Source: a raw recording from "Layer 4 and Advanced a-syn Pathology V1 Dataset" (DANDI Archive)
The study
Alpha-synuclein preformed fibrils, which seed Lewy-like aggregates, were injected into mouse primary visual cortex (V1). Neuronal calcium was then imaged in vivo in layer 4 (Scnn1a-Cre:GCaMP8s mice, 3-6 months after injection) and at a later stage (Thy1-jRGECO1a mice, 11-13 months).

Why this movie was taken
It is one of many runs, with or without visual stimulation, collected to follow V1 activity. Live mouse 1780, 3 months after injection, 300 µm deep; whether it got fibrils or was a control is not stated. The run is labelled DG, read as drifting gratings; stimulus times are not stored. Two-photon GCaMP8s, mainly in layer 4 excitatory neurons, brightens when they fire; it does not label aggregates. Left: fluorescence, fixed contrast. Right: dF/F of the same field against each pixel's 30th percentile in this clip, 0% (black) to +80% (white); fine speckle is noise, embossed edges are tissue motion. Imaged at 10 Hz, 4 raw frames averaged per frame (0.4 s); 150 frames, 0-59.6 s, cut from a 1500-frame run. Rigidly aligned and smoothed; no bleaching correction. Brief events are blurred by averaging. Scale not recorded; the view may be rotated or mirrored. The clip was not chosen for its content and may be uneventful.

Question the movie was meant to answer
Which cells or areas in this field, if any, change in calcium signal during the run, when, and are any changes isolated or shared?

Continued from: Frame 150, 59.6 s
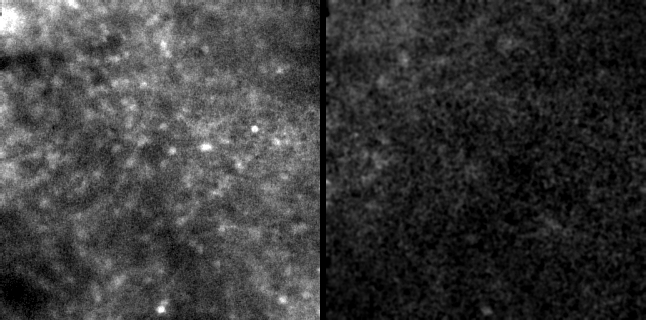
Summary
Layer 4 excitatory neurons relay visual input within V1. Spikes admit calcium, which GCaMP8s reports in somata and in the surrounding dendrites and axons. Two kinds of change occurred over the minute. Small elements, probably somata or thick processes, fired briefly, alone or in small groups. One rose while its surroundings were quiet (12.0-12.8 s) and tapered off, another stayed on from 20.8 to 23.6 s, and the round bright spot flared at 26.0 s. Several were active together at 1.6, 18.0 and 34.0 s, and at least five at 48.4-49.2 s. Meanwhile, a diffuse signal spread through the tissue and collapsed, often within a second, with troughs mostly about 4 s apart (4.4, 8.0, 12.0, 16.0, then 28.4, 32.4, 35.6, 40.4, 44.4 and 56.0 s). Neuropil in mouse layer 2/3 answers gratings reliably and coherently over at least 200 µm (PMC5519560), and layer 4 neuropil probably does likewise here. Dark tissue and the brightest spots change less, in proportion, than the tissue between, and the fine pattern stays fixed. Added light, a uniform detection change or refocusing alone therefore fits poorly. No lasting change was evident by the end.

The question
The movie answers most of it. Scattered elements change calcium in isolation, clearest at 12.4 s (shadow side), 22.4 s (near the shadow's end) and 26.0 s (round bright spot). Others change together, at 1.6, 18.0, 29.2-30.8, 34.0 and 48.4-50.0 s, though they do not all switch off together. A field-wide signal also changes: it is raised at 0.0, 33.6 and 45.6 s, nearly absent at 15.6 and 43.6 s, and moderate, mainly on the shadow side, at 59.6 s. Its 4.0 s rhythm keeps a stable phase throughout and carries about a third of its variance. The same period appears in another grating run from this mouse (400 µm deep) and in one from another mouse, but not clearly in a spontaneous run. The gratings therefore probably pace it. However, two other grating runs, one from this mouse at 5 months, lack it, and stimulus times are missing. Which element is a soma is often uncertain, and alpha-synuclein pathology cannot be linked to any event.

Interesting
1. The same elements re-fired together. One beyond the shadow and one left of and below the central bright spot rose jointly at 29.2-30.8, 33.2 and 45.2 s, and three others at 53.6-54.0 and 56.4-56.8 s. Meanwhile, close neighbours near the shadow's end fired at different times (18.0, 20.8, 29.2, 59.2 s). They may share or differ in tuning or input. Confidence is moderate. Segmenting the raw 10 Hz data and mapping each one's orientation tuning would test this.

2. The region leading the diffuse rise changed from cycle to cycle: the tissue around the round bright spot at 20.0 s, lower tissue at 38.0 s, upper at 40.8 s. Successive gratings, or arousal, may recruit different neuropil. Confidence in a neural cause is moderate. Stimulus times, running, pupil and a calcium-independent reference channel would settle it.

3. The brightest spots stay bright throughout and follow the field only partly, yet the round one rose at 10.0, 26.0 and 54.0 s and became a dark hole in dF/F at 41.6 s. It may have high indicator content or raised resting calcium; the hole may be focus, motion or weak response amid rising neuropil. Confidence is low to moderate. A z-stack, lifetime imaging of a suitable calcium sensor and later phospho-synuclein staining would show its identity, calcium level and any link to aggregates.

